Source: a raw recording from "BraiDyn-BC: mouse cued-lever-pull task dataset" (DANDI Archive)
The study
Water-restricted, head-fixed mice learned over 15 sessions to pull a lever with the right forelimb within 1 s of a tone and hold it for a water drop, while the dorsal cortex was imaged.

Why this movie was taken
One of many recordings collected to relate cortex-wide activity to movement and learning; not chosen for its content. Awake female VGluT1-Cre::Ai162 mouse VG1-GC#54, 122 days old, training day 10 (46 of 84 trials rewarded). GCaMP6s in excitatory neurons reports population calcium, not single cells, through intact skull. Olfactory bulbs top, visual cortex bottom, left hemisphere left. Left panel: blue-excited fluorescence, fixed contrast, motion-corrected. Right: blue minus violet dF/F against each pixel's 25th percentile in the clip, -6.5% (black) to +23.7% (white); some blood-flow signal remains on vessels. 0 to 59.4 s, 199 frames, each averaging 9 raw frames (about 0.3 s), so fast events blur. No length scale. Tones: successful pull 9.6, 27.3, 59.1 s; too short 3.9 s; missed 16.8, 34.3 s. Water: 9.9, 27.7 s. Other pulls include 20.4, 22.5, 38.9-44.0 (several), 47.3, 49.5, 52.9-54.2 s. Longest licking: 9.8-17.3 s. Load-sensor movement is high around 50-59 s, low around 24-26 s.

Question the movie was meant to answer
How, if at all, does activity across dorsal cortex vary with tones, pulls, licking, water and body movement?

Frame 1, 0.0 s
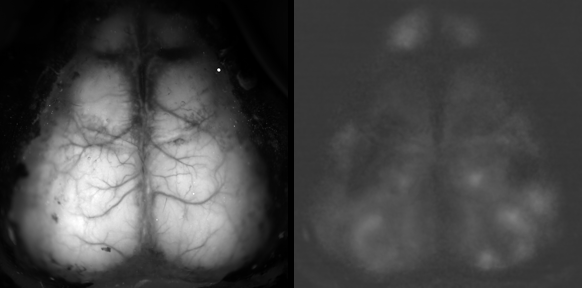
The dorsal cortex of this mouse is a sheet of linked areas. Frontal motor areas plan and drive the forelimb and tongue, somatosensory areas behind and lateral to them receive touch and body-position signals, visual areas lie at the back, and medial retrosplenial cortex flanks the midline. Excitatory neurons carry most of the traffic between these areas, and the corpus callosum couples the hemispheres. When these neurons fire, calcium enters and GCaMP6s brightens, outlasting the spikes by up to a second or so, so each patch reports pooled activity of cell bodies and neuropil. The task asks how hearing a tone, pulling with the right forelimb (controlled mainly by left motor cortex), licking and general movement recruit this network.

Before the first tone, the cortex is in a low, patchy state rather than silent. Frontal motor cortex sits near its baseline and lateral somatosensory cortex slightly below it, while visual areas hold modest patches, an arc on the left and several spots on the right. A small pair of parietal or trunk/hindlimb foci, stronger on the right, suggests callosal or shared input. The olfactory bulbs are also raised, perhaps from sniffing. This is probably spontaneous activity or ongoing vision, since no task event has yet occurred.

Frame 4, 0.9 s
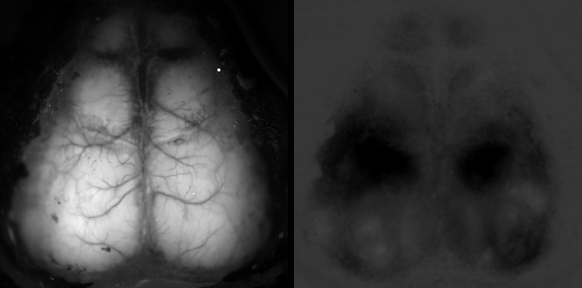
Excitatory activity in somatosensory cortex of both hemispheres falls sharply, with no tone, listed pull or reward to account for it. The drop begins in lateral somatosensory cortex by 0.3 s, more strongly on the left, extends medially and is steepest around 0.6 s. By 0.9 s limb and trunk territories on both sides lie about 6% below baseline, and their cores reach the lowest level the map can show, so the true depth is unknown. The left zone is broader. The right parietal or trunk/hindlimb focus has been lost in this trough, and the visual patches and olfactory bulbs have faded too, while frontal motor cortex dips only slightly.

This is probably a shared pause in firing, as calcium is cleared faster than spikes replenish it. The mouse is nearly still, with load-sensor movement at about a third of its session average, so reduced body input and lower arousal are plausible; callosal coupling or common thalamic drive could align the hemispheres. The broad, areal shape does not follow vessels, which favours neurons, but incompletely corrected blood-volume change could exaggerate the dip.

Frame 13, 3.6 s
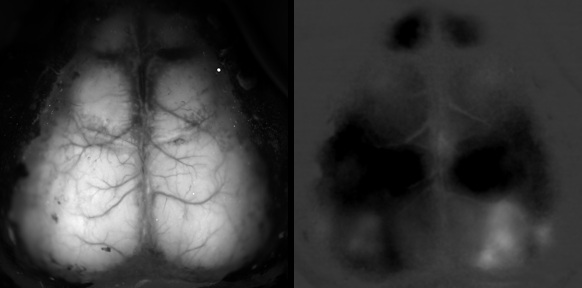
Frontal motor cortex fires a brief bilateral burst while limb and trunk somatosensory cortex stays suppressed, so the earlier trough was not a cortex-wide shutdown. The trough deepens at 1.2 s and right visual cortex joins it. By 1.8 s both frontal areas are well above baseline and lateral somatosensory cortex has recovered; the burst peaks at 2.1 s at about 10% and is gone by 2.7 s. Small foci between limb and visual cortex, probably parietal or higher visual areas, join it on both sides, the left first. No tone, listed pull or lick accompanies it, and load-sensor movement is low. That favours internally generated frontal activity or a facial movement too small for the sensor.

Somatosensory cortex then sinks again, including its lateral parts, by 3.0 s. Excitatory neurons in right visual cortex become active from about 3.0 s and reach about 8% by 3.6 s, while most of left visual cortex stays at or below baseline, perhaps from one-sided visual input or local spontaneous activity. This precedes the 3.9 s tone, so it cannot be a tone response. The olfactory bulbs fall further. Vessels stand out from 2.4 s, probably residual blood flow lagging the burst.

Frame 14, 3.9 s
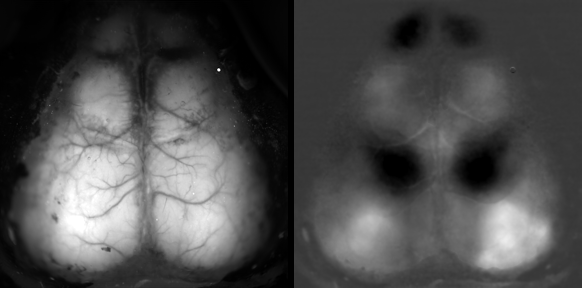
Much of the dorsal cortex activates together around the tone, while a core of limb and trunk somatosensory cortex stays suppressed on both sides. Within one frame the lateral somatosensory areas climb out of their trough, both frontal motor areas rise, and retrosplenial cortex lifts about as much as the frontal areas, although the bright midline vessels may add to it. Visual cortex becomes strongly active, at about 20% on the right and 13% on the left: the right side, already rising before the tone, strengthens and spreads laterally, and the left now joins it.

A rise this broad, fast and bilateral suggests a shared drive, probably alerting by the tone through thalamic and neuromodulatory inputs, with the start of the too-short pull possibly contributing. Tones can also trigger whisking and small body twitches in mice (PMC13326863), so movement set off by the sound is another route. Tone and pull cannot be separated at 0.3 s per frame, and the visual part at least began earlier. Frontal activity is not stronger on the left, so nothing here singles out right-forelimb control. The limb troughs survive for now, so this drive either spares them or reaches them later. The olfactory bulbs also remain low.

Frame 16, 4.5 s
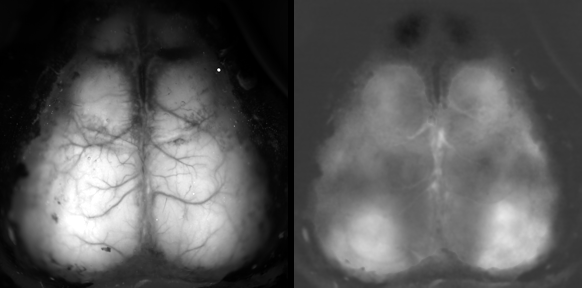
Limb and trunk somatosensory cortex now joins the activation, about 0.3 s behind the frontal and visual areas, so the drive is staggered, although these areas also started from a deeper trough. Most of both troughs fills by 4.2 s and little remains at 4.5 s, with a slightly darker remnant on the right. This steep rise needs renewed firing, since calcium clearance can only lower the signal. Touch and limb-position feedback from the too-short pull probably contributes, but limb cortex gains equally on both sides, which also fits body movement or arousal.

Both frontal motor areas gain mainly by 4.2 s; the left then levels off while the right keeps rising to 4.5 s, so there is still no left bias for the right forelimb. The lick sensor is touched at 4.2-4.5 s, so tongue and jaw movement probably adds to this frontal activity and to the continuing rise in lateral somatosensory cortex, even without water. Left visual cortex nearly catches up with the right. Retrosplenial cortex lifts briefly and already eases. The olfactory bulbs recover partly. The bright midline vessels probably carry residual blood-flow signal, not neuronal activity.

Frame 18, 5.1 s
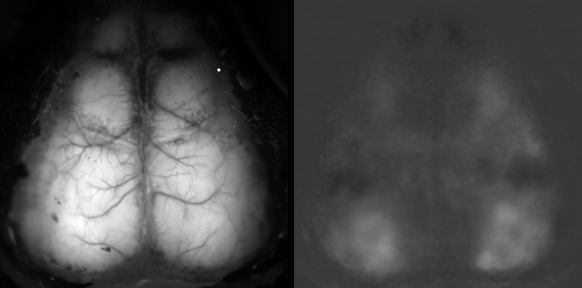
The broad activation is ending, and most of the dorsal cortex returns toward baseline within about 0.6 s, while visual cortex keeps firing above it. Frontal motor areas lose most of their signal, the left ahead of the right at 4.8 s. By 5.1 s only weak lateral frontal activity remains, stronger on the right and continuing toward lateral, probably face-related, somatosensory cortex. For GCaMP6s, a fall this fast implies that firing dropped abruptly as the drive from tone, movement or arousal ended. The asymmetry again gives no sign of left-dominant forelimb control, and the short pull brought no water to prolong activity.

Suppression is now clearest in small bilateral patches of lateral somatosensory cortex, possibly whisker territory, rather than in the medial limb and trunk areas. Visual activity fades more slowly, fitting its partly separate, earlier start. The midline vessel signal, which had built up since 2.4 s as blood-volume change might, vanishes by 4.8 s. That is too quick for an ordinary blood-flow response, yet the cortex shows no measurable overall sideways shift, so a sudden change in vessel filling or out-of-plane movement is more likely.

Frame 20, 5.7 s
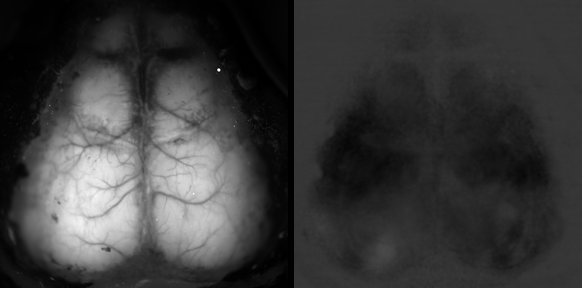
Most of the dorsal cortex now drops from fading activation into suppression, and somatosensory cortex falls deepest. The small lateral patches seen at 5.1 s were where this trough began: by 5.4 s the left one has broadened while the right stays compact, and by 5.7 s both sides are deep and extend medially into limb territory. The lateral start and broader left zone resemble the 0.9 s trough, so this may be a recurring network pause, perhaps as movement or arousal subsides after the unrewarded pull.

Frontal motor areas sink only modestly below baseline. Visual cortex, which had outlasted the rest, loses most of its signal by 5.4 s; a weak left medial focus survives, while parts of right lateral visual cortex fall below baseline. Reduced firing with calcium clearance probably dominates. Incompletely corrected blood-volume increase after the activation could deepen the dip, but visual cortex was more active beforehand yet falls less far below baseline, so blood volume alone is an unlikely explanation.

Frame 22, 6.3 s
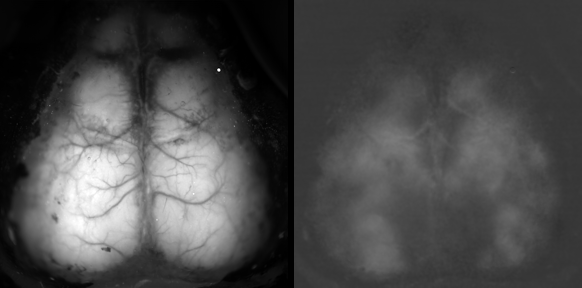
The trough gives way to another broad bilateral activation, this time with no tone, listed pull or water. Recovery begins in the medial limb and trunk somatosensory areas at 6.0 s, including a faint right parietal or trunk focus, while lateral somatosensory cortex and right lateral visual cortex are still suppressed. By 6.3 s those areas have also risen, along with both frontal motor areas and visual cortex on both sides. Such a rise requires renewed firing.

At 3.9 s the limb and trunk areas lagged; here they lead. That order would fit body-movement feedback, such as a postural shift or an unlisted limb movement, although a spontaneous rebound or arousal change is possible. The frontal response is slightly stronger on the right, so it again shows no left forelimb bias. Retrosplenial cortex and the medial frontal strip rise least, so recruitment is regional. The olfactory bulbs stay low. Vessels reappear near the midline as at 4.5 s, probably from tissue movement or residual blood flow.

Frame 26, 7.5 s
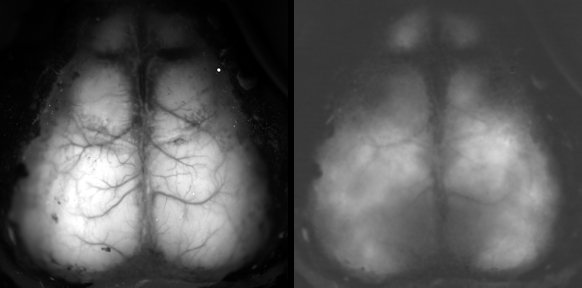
Somatosensory cortex now drives the strongest activation so far, building for over a second without a tone, listed pull or water. Limb territory leads on the right by 6.6 s and is strongest there at 6.9-7.2 s. It then levels off while the left side and lateral somatosensory areas keep rising, so the hemispheres are nearly matched by 7.5 s. Such a sustained climb needs continued firing. The right lead suggests left-body movement or touch, perhaps a paw or postural adjustment, rather than the lever-pulling right forelimb. Callosal input or rising arousal could recruit the other side.

Frontal motor areas rise less, which favours sensory feedback over a mainly motor burst. Left visual cortex weakens until 6.9 s, then recovers as activity spreads laterally on both sides. The olfactory bulbs activate from 6.9 s, the left more strongly, possibly with sniffing. Retrosplenial cortex lags, so recruitment remains regional. The midline vessels, bright at 6.3 s, now stand out dark, probably because blood absorbs light and lacks the neuronal signal around it.

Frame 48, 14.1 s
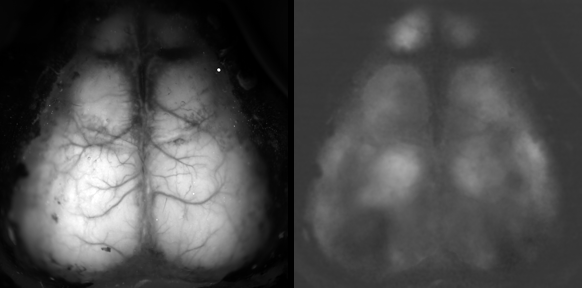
Body movement, then the pull and reward consumption, reshape the broad activation into a limb and orofacial pattern. The surge peaks at 7.8-8.4 s, when frontal, lateral somatosensory and visual cortex have joined limb cortex, and is already waning by 8.7 s, before the tone, while the left olfactory bulb drops below baseline. From the 9.6 s tone and pull, limb, lateral and frontal areas climb again while visual cortex rises little. By 10.2 s the left forelimb area has gained about twice as much as the right (8% against 4%) and left limb cortex reaches 20% against 16%. This fits touch and limb-position feedback from the right forelimb, which holds the lever until 11.6 s. Frontal cortex shows no such left bias. The bright midline vessels probably reflect movement or blood flow.

With water and licking under way, anterolateral frontal and lateral, probably mouth and face, somatosensory cortex peak at about 10.5 s on both sides. This fits tongue and jaw control, known from a frontal tongue-jaw motor area in mice (PMC6859494), plus oral feedback. Both fade by 12.0-14.1 s although licking continues, suggesting that lick onset, water contact or arousal drives them more than licking itself.

Paired limb/trunk foci persist, stronger on the left, after the lever is released, perhaps from posture or paw contact. Left visual cortex sinks below baseline by 12.9 s, then partly recovers, while the olfactory bulbs activate again, mainly on the left.

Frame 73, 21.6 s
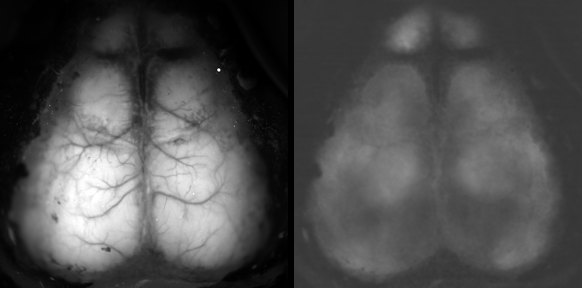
Somatosensory and visual cortex now move in opposite directions. From 14.7 s left limb cortex surges and spreads forward toward motor cortex, reaching about 16% against 9% on the right at 15.0 s. This fits right-limb movement or touch, although no pull is listed then. It subsides by 16.5 s, while visual cortex sinks into paired troughs.

The missed 16.8 s tone is followed within about 0.3 s by a small, broad bilateral rise. At 17.1 s frontal and lateral somatosensory areas gain about 3%, and visual cortex climbs briefly out of its troughs, falling back by 17.4-17.7 s. No pull follows, so pulling did not cause this, but the tail of the long licking bout, body movement or tone-triggered alerting could. The visual troughs precede the tone and remain at 18.0 s, after the licking, so neither fully explains them. Reduced visual drive or a slow state change is possible.

Visual cortex recovers by 19.2 s, and frontal and right lateral areas dip below baseline by 20.1 s. Around the 20.4-20.9 s pull, with licking from 20.5 s, almost the whole cortex activates: left somatosensory cortex is first above baseline at 20.4 s, both sides follow at 20.7 s, and activity peaks at 21.0-21.3 s. By 21.6 s it is easing, leaving paired limb foci. Movement, touch feedback and arousal could all contribute. The olfactory bulbs stay active throughout, so their drive is largely independent of these swings.

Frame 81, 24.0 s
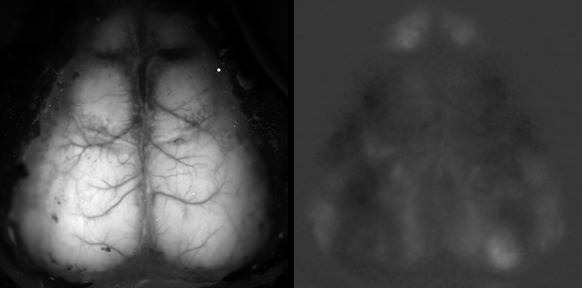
A compact patch of left forelimb somatosensory or adjacent motor cortex now gives a clear candidate for a right-forelimb signal. It is already faint at 21.6-21.9 s, strengthens around the 22.5 s pull and stays bright to 23.1 s, standing out from its surroundings several times more than the matching right spot. Its early start could reflect reaching or gripping, with touch and limb-position feedback adding to it. The same patch had also stood out at 15.0-15.3 s, when no pull was listed, so it probably reports right-paw use or touch more generally. Lateral somatosensory cortex on both sides peaks at 22.8 s, probably with wider face or body movement, while the medial limb/trunk foci fade and visual cortex sinks into paired troughs.

Between 23.1 and 23.7 s this activity collapses. By 24.0 s, as load-sensor movement becomes low, frontal and lateral somatosensory areas lie at or below baseline, which fits lost movement feedback or lower arousal. A right visual focus emerges at 23.1 s and persists, much as in the quiet spell before 3.9 s, suggesting spontaneous or one-sided visual activity. The olfactory bulbs weaken too but stay raised, so they are only partly independent of the cortical swings.

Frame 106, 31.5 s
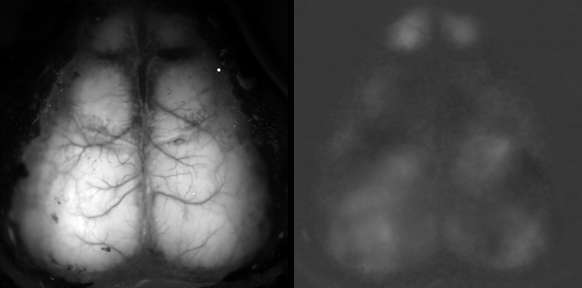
Limb and trunk somatosensory cortex sinks below baseline while the mouse is still, then rejoins the network with tone, pull and reward. During low movement at 25.2-25.5 s both sides fall to about -4 to -5%, the right deeper, which fits reduced body feedback, although a shared internal pause is possible. Visual cortex stays active on the right and then on both sides to 26.7 s, but by 27.0-27.3 s it too is below baseline and nearly the whole dorsal cortex is low.

The 27.3 s tone and the pull from 27.5 s end this quiet state. Within one frame frontal, lateral somatosensory and visual cortex rise on both sides, and left visual cortex climbs from about -3% to 10% by 27.9 s. The jump resembles that at the 3.9 s tone, again with visual cortex strongest and limb cortex lagging by about 0.3 s. Alerting, sound-triggered movement and the pull itself cannot be separated.

During the hold to 29.1 s, with water and licking, frontal and lateral face areas peak by about 28.5 s, limb cortex becomes active, and a compact left forelimb focus like that at 22.5 s stands out at 28.5-29.7 s, fitting right-paw grip or feedback. Paired limb foci, stronger on the left, then outlast the frontal activity as visual cortex dips at 30.3 s. This broadly repeats the first reward's sequence. By 31.5 s limb activity wanes and visual cortex recovers. The bright vessels and cortical rim at 29.1 s probably reflect movement or blood flow.

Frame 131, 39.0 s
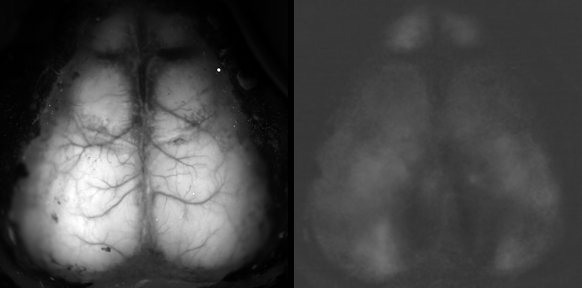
The cortex keeps cycling between areal patterns without reward, and the missed 34.3 s tone brings no detectable jump, unlike the missed 16.8 s tone. At 32.7 s left lateral somatosensory cortex and right visual cortex sink into troughs while left visual cortex stays active, so local or one-sided drive can override callosal coupling. From 33.0 s, before the tone, anterolateral frontal, lateral face and paired limb areas become active. The lick sensor is touched at 32.7-34.5 s, so this pattern, which I linked to reward consumption, accompanies dry licking as well and probably reflects orofacial movement more than water. At 35.4 s, after the tone, activity is lower, with right visual cortex suppressed again.

At 36.3-36.9 s frontal and limb sensorimotor cortex surge, with the right frontal area strongest, while the olfactory bulbs dip. Another short licking bout at 36.3-36.8 s makes orofacial movement a likely contributor, alongside wider body movement or arousal. The surge has faded by 37.8 s, leaving weak paired limb foci. As the 38.9 s pull begins, with another lick contact, somatosensory cortex and patches of visual cortex rise on both sides, more on the left.

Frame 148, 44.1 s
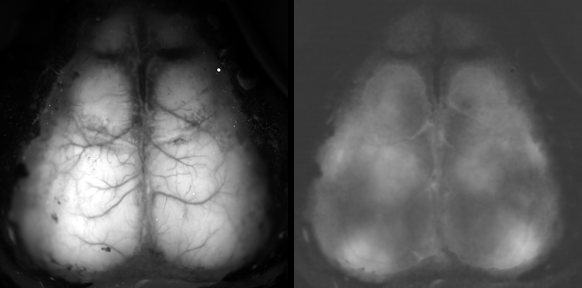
Several untoned pulls recruit limb somatosensory cortex on both sides, but not as one fixed pattern. Just after the 38.9 s pull, activity peaks at 39.3 s with left limb cortex at about 7% against 4% on the right, and a compact left forelimb focus lingers to 39.9 s. This left bias fits right-forelimb feedback. Activity then shrinks to weak forelimb foci as medial visual and retrosplenial cortex dip. It builds again from 40.5 s, before the 41.0 s pull, to a nearly symmetrical limb surge of about 8% at 41.4 s. Frontal motor areas rise little, which favours touch and posture feedback over a mainly motor command, and the symmetry suggests wider body movement or shared arousal; still, the left forelimb focus stands out within it.

The surge wanes by 42.3 s despite the 42.0 s pull. At 43.2 s lateral somatosensory cortex is in paired troughs while visual cortex becomes active, more on the right, and the olfactory bulbs have faded.

From 43.5 s, as the last pull of this series and a licking bout begin together, frontal, limb, lateral face and visual areas all climb. By 44.1 s limb and visual cortex are strongest, visual cortex having started earlier. Pulling, licking and arousal can drive this without tone or water. The bright midline vessels and cortical rim suggest that tissue movement or blood flow inflates the overall rise, although the distinct areal peaks favour neuronal activity.

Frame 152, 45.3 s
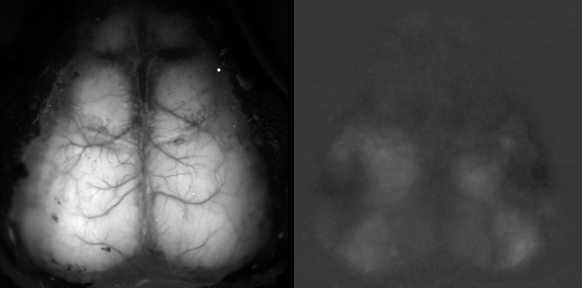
The broad activation ends area by area after the last pull of the series, and limb somatosensory cortex outlasts the frontal areas. Its excitatory neurons are still gaining at 44.4 s, more strongly on the left, when left visual cortex is already fading. Frontal motor cortex loses most of its signal between 44.7 and 45.0 s, while paired limb foci stay clear, the right one narrowing with a small separate spot anterolateral to it. This order fits touch and posture feedback outlasting motor drive, and the early left emphasis could include the right forelimb, though bilateral activity still points to wider body movement.

By 45.3 s frontal cortex is near baseline, limb and visual foci are weak, and lateral somatosensory cortex sinks into paired troughs. The 5.1 s collapse looked similar, which suggests a recurring drop in probably whisker-related firing as movement or arousal subsides. The midline vessel signal disappears by about 44.7 s, before the limb foci, so those foci are probably neuronal.

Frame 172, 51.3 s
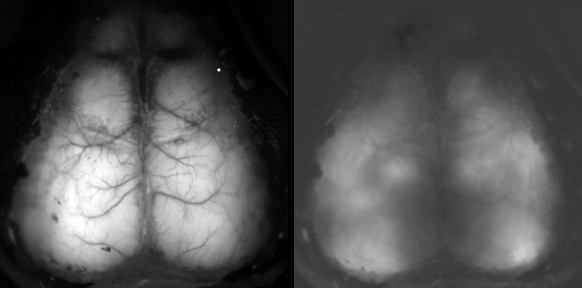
Limb somatosensory cortex sinks while the mouse is quiet, then surges from the moment of a pull as body movement becomes high. After 45.3 s the lateral troughs deepen into limb territory on both sides by 46.2 s, while visual foci persist and load-sensor movement is less than half its average. From 46.8 s, about half a second before the 47.3 s pull, small medial frontal patches become active, more on the left, peaking at about 3% at 47.1 s. This would fit preparation of the pull, though one event cannot show it. After the pull, limb cortex recovers only briefly and partly, as a left lateral somatosensory, probably whisker, patch and visual cortex peak at 47.7 s; by 48.3 s the troughs return.

The suppression is deep and broad again at 49.2 s, and the olfactory bulbs sink with it. With the 49.5-49.8 s pull, limb cortex climbs from about -5% to baseline within 0.6 s and stands above it on both sides by 50.1 s, reaching further laterally on the left at 50.4 s. At 51.3 s activity fills lateral somatosensory and visual cortex, with weaker frontal activity and a compact left limb/trunk focus. Retrosplenial cortex lags, so recruitment stays regional. The pull coincides with the start of this surge, but its growth after release fits touch, posture feedback and arousal from wider movement, since no tone or water occurs.

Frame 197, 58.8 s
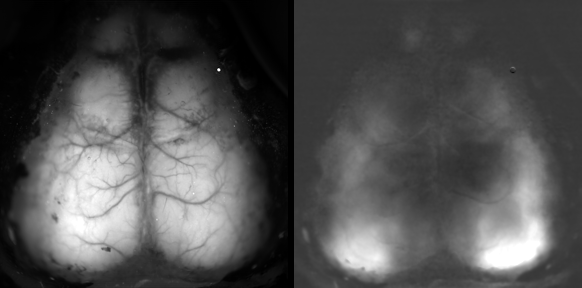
Visual cortex becomes the dominant active area while limb somatosensory cortex returns to baseline, although body movement stays high. Movement may help start a limb surge, but high load-sensor movement alone does not sustain one.

Limb/trunk and lateral somatosensory cortex first peak at 52.5 s, before the 52.9-54.2 s pulls, and limb cortex eases to about 11% by 53.7 s. Toward the end of the pulling, with a lick contact at 53.9 s, limb cortex surges a second time, to about 18% on the left and 15% on the right at 54.3-54.6 s. The left forelimb area reaches 16% while the right stays near 11%, which fits right-paw touch and position feedback. Midline vessels are bright around 52.5 s and most of all at 54.0 s, so tissue movement or blood flow probably inflates part of this. Limb cortex then fades steadily and is near baseline by 58.8 s.

Right visual cortex is already strongly active at 52.8-53.4 s (16-18%), joined by a posterolateral strip toward probably whisker cortex. It dips to about 11% at 57.0 s and then reaches its highest level, about 23%, at 57.9 s; left visual cortex nearly catches up only by 58.8 s. This precedes the 59.1 s tone. Changed visual input or arousal-boosted gain, known in moving mice, could drive it. The left olfactory bulb dips deeply at 51.9-52.8 s; both bulbs activate at 55.2-57.6 s, perhaps with sniffing, then fade.

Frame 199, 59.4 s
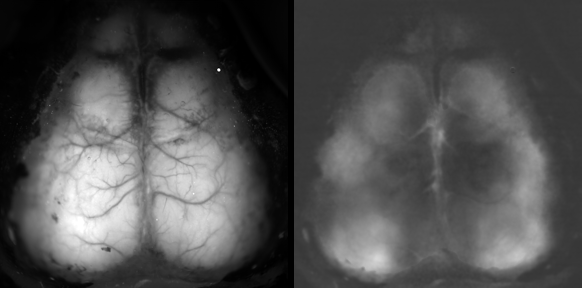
Frontal motor and lateral somatosensory cortex activate on both sides just after the 59.1 s tone and successful pull, as visual cortex declines but remains the most active area. Visual firing drops first, by 59.1 s, and more on the right, until the two sides match at about 11% at 59.4 s. Frontal areas are still low at 59.1 s; by 59.4 s both have risen to about 5-6%, with a distinct left lateral, probably face or whisker, patch, and the right lateral strip persists. Limb/trunk cortex stays close to baseline, slightly lower on the right.

A similar frontal rise ahead of limb cortex appeared near the tones at 3.9 s and 27.6 s, so alerting plus movement preparation or orofacial movement probably contributes. No water is listed yet, so reward is not needed. The left frontal area does not dominate, so a right-forelimb command is not resolved. The suddenly bright midline vessels suggest tissue movement or blood flow inflates the rise, but falling right visual signal argues against a uniform artefact. Across the clip, tones and pulls meet a changing network state rather than evoke one fixed map.

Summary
Excitatory neurons in linked cortical areas fire in shifting, largely bilateral patterns, which GCaMP6s reports as pooled calcium. Matching areas in the two hemispheres rise and fall almost together (correlations about 0.9 or higher), probably through shared thalamic input, callosal coupling and arousal. Somatosensory cortex paused at 0.9 s in a nearly still mouse, and frontal cortex burst alone at 2.1 s. Broad activation accompanied the 3.9 s tone and short pull. Limb cortex surged without a listed event by 7.5 s, and the whole-cortex signal peaked near 8 s. Pull, water and licking brought limb, frontal and lateral, probably orofacial, activity at 10.2-10.8 s; paired limb foci remained at 14.1 s. A brief rise followed the missed tone at 17.1 s. Stillness brought limb troughs at 25.2 s, and the 27.3 s tone and pull ended a cortex-wide low. Repeated pulls accompanied changing patterns, including a left-biased peak at 39.3 s and a limb surge at 41.4 s. Limb cortex surged twice, at 52.5 and 54.3-54.6 s, then returned to baseline while right visual cortex reached its maximum at 57.9 s. At 59.4 s frontal and lateral areas rose after a successful pull, with visual cortex still strongest.

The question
Yes, most clearly with body movement. In 2 s bins, mean cortical signal follows the load sensor closely (correlation 0.88; 0.58-0.90 in three other sessions from this and two other mice). Limb troughs fall in still periods (0-4, 24-27, 46-49 s), although limb cortex also faded during high movement at 56-59 s. Licking goes with frontal activity about 5% higher than at other times, more than the cortex-wide difference, including dry licking at 32.7-34.5 s; it peaked near lick onset and faded during the longest bout. During pulls the left forelimb area gains about 1.6% relative to the right, and its compact left focus recurs around many pulls (9.9, 22.5, 28.5-29.7, 39.6, 41.4 s). The focus recurred in another session of this mouse, but also appeared without a listed pull at 15.0 s. Frontal cortex shows no left bias; the right gives larger swings in both sessions, perhaps partly for optical reasons. Frontal activity rose after five of six tones, one of them missed (16.8 s), but not after 34.3 s. Pulls followed the other four, and water came with pulling and licking, so neither can be isolated. Few events, 0.3 s averaging and residual vessel signal limit causal claims.

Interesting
1. Near tones at 3.9 and 27.6 s, frontal, lateral and visual areas rise before limb/trunk cortex, which starts from a trough. This could be sensory gating before movement, or simply absent limb input in a quiet mouse. The lag is visible, but gating is a guess; at 9.6 and 17.1 s limb cortex was already active. Test by aligning many trials to tone and paw video, split by prior stillness, with thalamic or inhibitory-neuron recordings.

2. Visual and somatosensory cortex often diverge (somatosensory high at 14.1 s, visual high at 5.1 and 58.8 s), and right visual cortex leads before the 3.9 s tone and from 52.8 s. Competing network states or one-sided visual input could explain this. I am moderately sure of the pattern, not its cause. Test with full-session correlations, pupil tracking and darkness.

3. The olfactory bulbs are only weakly tied to cortical swings or body movement here, perhaps because sniffing drives them. The left bulb swings about twice as much as the right. It is also brighter, and the map damps dim pixels, so optics and processing probably explain part of this; the left-only dips at 8.7-9.3 and 52.5 s are harder to explain that way. Test with bilateral airflow recordings and alternating nostril occlusion.

